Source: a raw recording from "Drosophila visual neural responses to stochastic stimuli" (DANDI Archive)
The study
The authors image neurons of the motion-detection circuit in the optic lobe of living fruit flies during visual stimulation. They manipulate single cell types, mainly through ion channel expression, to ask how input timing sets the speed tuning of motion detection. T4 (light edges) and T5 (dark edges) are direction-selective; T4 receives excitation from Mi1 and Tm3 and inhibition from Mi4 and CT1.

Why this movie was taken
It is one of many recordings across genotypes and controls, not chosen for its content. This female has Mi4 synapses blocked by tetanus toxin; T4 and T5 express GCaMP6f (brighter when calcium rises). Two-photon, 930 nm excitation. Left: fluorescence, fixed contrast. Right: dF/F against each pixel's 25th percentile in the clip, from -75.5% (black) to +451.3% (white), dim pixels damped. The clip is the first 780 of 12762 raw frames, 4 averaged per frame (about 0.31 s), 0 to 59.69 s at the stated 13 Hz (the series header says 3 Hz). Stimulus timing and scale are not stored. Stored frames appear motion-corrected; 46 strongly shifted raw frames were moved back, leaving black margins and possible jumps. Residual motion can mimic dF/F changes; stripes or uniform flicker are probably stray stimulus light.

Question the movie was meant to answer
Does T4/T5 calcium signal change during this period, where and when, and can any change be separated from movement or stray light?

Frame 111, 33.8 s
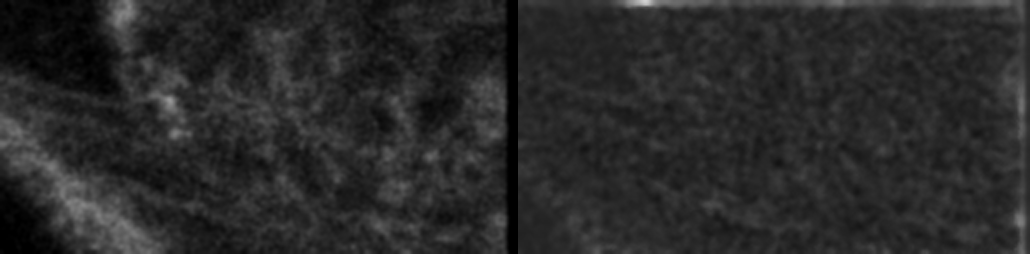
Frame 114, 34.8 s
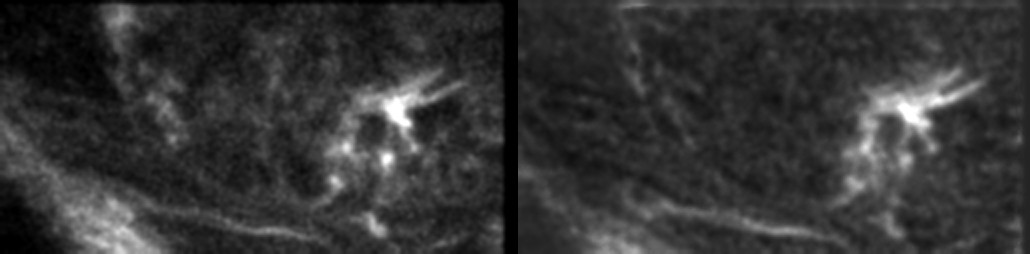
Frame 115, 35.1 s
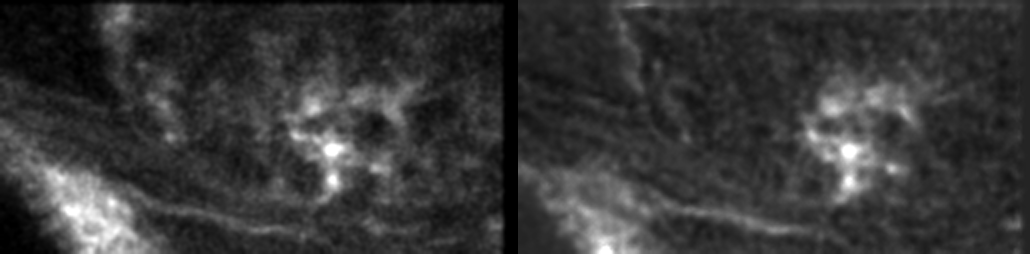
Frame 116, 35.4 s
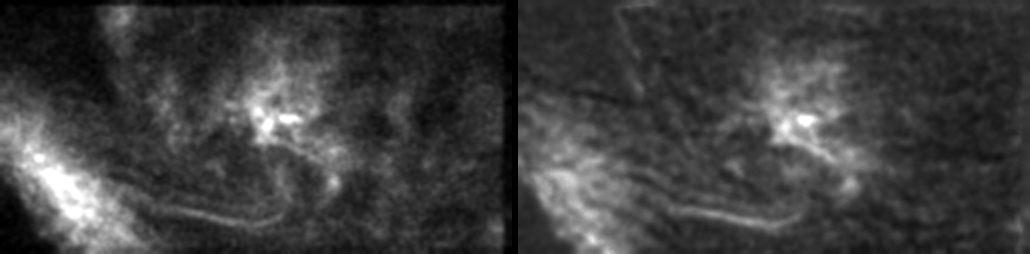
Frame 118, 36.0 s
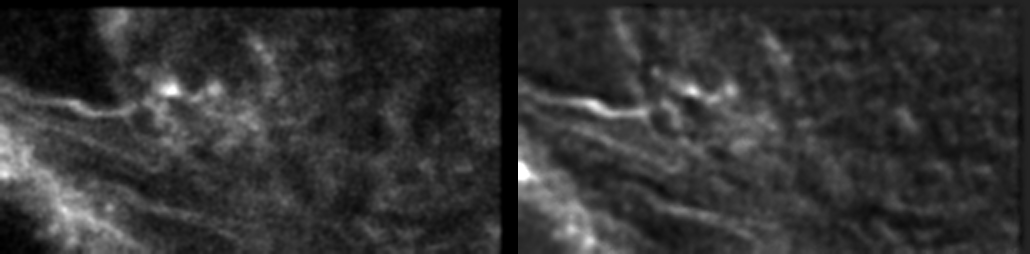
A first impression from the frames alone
Neighbouring linking neurites appear to light up in nested order, each leading to the arbor active at that moment. Seen: at 34.8 to 35.1 s a long neurite from the band side reaches the arbors nearer the far edge. At 35.4 s a neurite with an upturned hook ends closer to the strand. At 35.7 s several parallel neurites glow, and at 36.0 s the brightest runs along the strand side to the strand tip. In the outward sweep the strand-tip neurite is bright first (11.1 s), and neurites farther from it are visible later. Established: T4 axons carry a retinotopic map from medulla to lobula plate. Inference: the wave may be reading out the axon-by-axon wiring between two compartments of the same cells, with neighbour order kept. This goes beyond the notes, which treat one hooked neurite as a possible link. Displacement at 35.7 to 36.0 s sharpens neurites and is the main alternative.

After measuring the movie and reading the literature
Nerve fibres light up roughly in spatial order
When activity swept across a fly's motion-detecting cells, neighbouring thin fibres brightened roughly one after another in one clear sweep and less surely in a reversed one, which fits the known orderly wiring but does not show which fibre feeds which ending.

The tests that would prove the wiring claim could not be run: there is no unaveraged recording, volume stack, sparse labelling or stimulus record. The order test that could be run does not establish the inward sweep on its own.

T4 cells take signals from dendrites in the deepest medulla layer to the lobula plate. If neighbours view neighbouring points, a moving feature should light them in order. The first reader proposed that thin fibres between the band and the arbors show this.

Fibres do brighten. Ridge detections occur in 1 and 3 of 149 non-sweep frames in the two windows, and in none of nine frames of a later sweep in which the band is silent. Outward, the detections move deeper in 10 of 10 and 9 of 9 frame pairs (p=0.083, 0.042). Inward, 7 of 8 and 4 of 6 pairs run the other way (p=0.17, 0.5). The intermediate sweep cannot be scored. So order is clear in one of three band-active sweeps and only suggestive in the reversed one. Band and arbor activity move together in both directions.

Movement is not the main cause, but matters. Eleven of thirteen similarly shifted frames show no ridge; two do. Frame 117, central to the inward order, aligns poorly. Glow also matters: fibre excess over flanks is strong in frames 82 and 114-116, absent in 40 and 117.

The excerpting could shape the result. Four raw frames are averaged, so several fibres merge into one frame and no delay can be measured. Frames 38-39, in the clearest sweep, were moved back with parts lost. Baseline is computed within the clip, but I used the fluorescence panel. A single plane hides fibres that leave it. One-minute excerpts give few sweeps.

'Each leads to the active arbor' agrees by eye in three of four fibre events; in frames 82-83 the hook lies about 80-105 enlarged pixels from the arbor centre. T4 cell body fibres share these bundles, so a lit fibre need not be that arbor's axon.

Among five other flies, fibres brighten in four by eye, but none shows order reversing between sweeps; one-direction order appears in parts of two. No claim about Mi4 block follows.

The nearest opened paper, PMC6797552, already shows order-keeping T4 fibres by EM; PMC8769539 images retinotopic terminals. What remains is a possible view of that order in fibre activity, seen in one fly. The source's full text was unavailable. I rate this as an expected consequence of known anatomy, of modest interest.

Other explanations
1. Displacement or focus change. For: frame 118 shift (7,-5), frame 117 poorly aligned (global NCC 0.51; local bundle fit 0.38 with a shift 4 px different from the global one); 2 of 13 shift-matched non-sweep frames also show ridges (177: y 116 and 146, z up to 5.8; 134: y 217, z 4.2). Against: 11 of 13 show none; sweep ridges reach z 15.3; shift is steady near (4,-2) through 113-116 while the band and arbor move; brightness correlates with shift size only -0.18 to +0.27 outside sweeps. 15% as main cause; likely contributes at 117-118.
2. Glow from band or arbor. For: flanks rise, exceeding the fibre in 40 and 117. Against: strong fibre excess in 82 and 114-116. 10%.
3. Cell body fibres or other-subtype fibres, not axons of the lit arbor. For: T4 cell body fibres share the bundles; mismatch in 82-83. Against: 3 of 4 events agree by eye. About 40% for some tracks; compatible with the main explanation.
4. Travel of signal along one cell: no test possible at 0.31 s; under 5%.
5. Stray light: thin, curved, local signals, not stripes; under 2%.

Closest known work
PMC6797552 (opened, passages read), nearest: EM of the second optic chiasm; same order-keeping parallel T4 fibres between medulla and lobula plate, with T4 cell body fibres in the same bundles; differs in being static anatomy. What is left: an activity sequence in these fibres.
PMC8769539 (opened, passages): moving ON/OFF edges, GCaMP6f in retinotopic T4/T5 terminals; the passages read concern terminals, not linking fibres.
PMC5047565 (opened, passages): calcium maps in T4/T5 terminals; no fibre sequence in passages read.
PMC5582866 (opened, passages): T4/T5 layers and direction tuning; no fibre sequence in passages read.
PMC9474608, source: could not be opened.

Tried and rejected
Order by pair counts with permutation: clear only outward. Profile Spearman values not used as significance tests, because neighbouring positions are not independent. Shift-matched frames: 2 of 13 show ridges. Hook-to-arbor matching fails in 82-83. Lower-right fibre is not specific to the later sweep. Other movies: no reversal. Not possible here: unaveraged frames (compartment delays), volume stack or sparse labelling (continuity), stimulus record (ON/OFF, direction).
Corrections to my first version: the statement that nine sweep frames overlap clip-edge or moved-back frames was wrong. The visible moved-back margins are in frames 38-39, with a trace in 40. The earlier 2-of-5 repeat count was loose and is replaced by 0 of 5 for reversal.

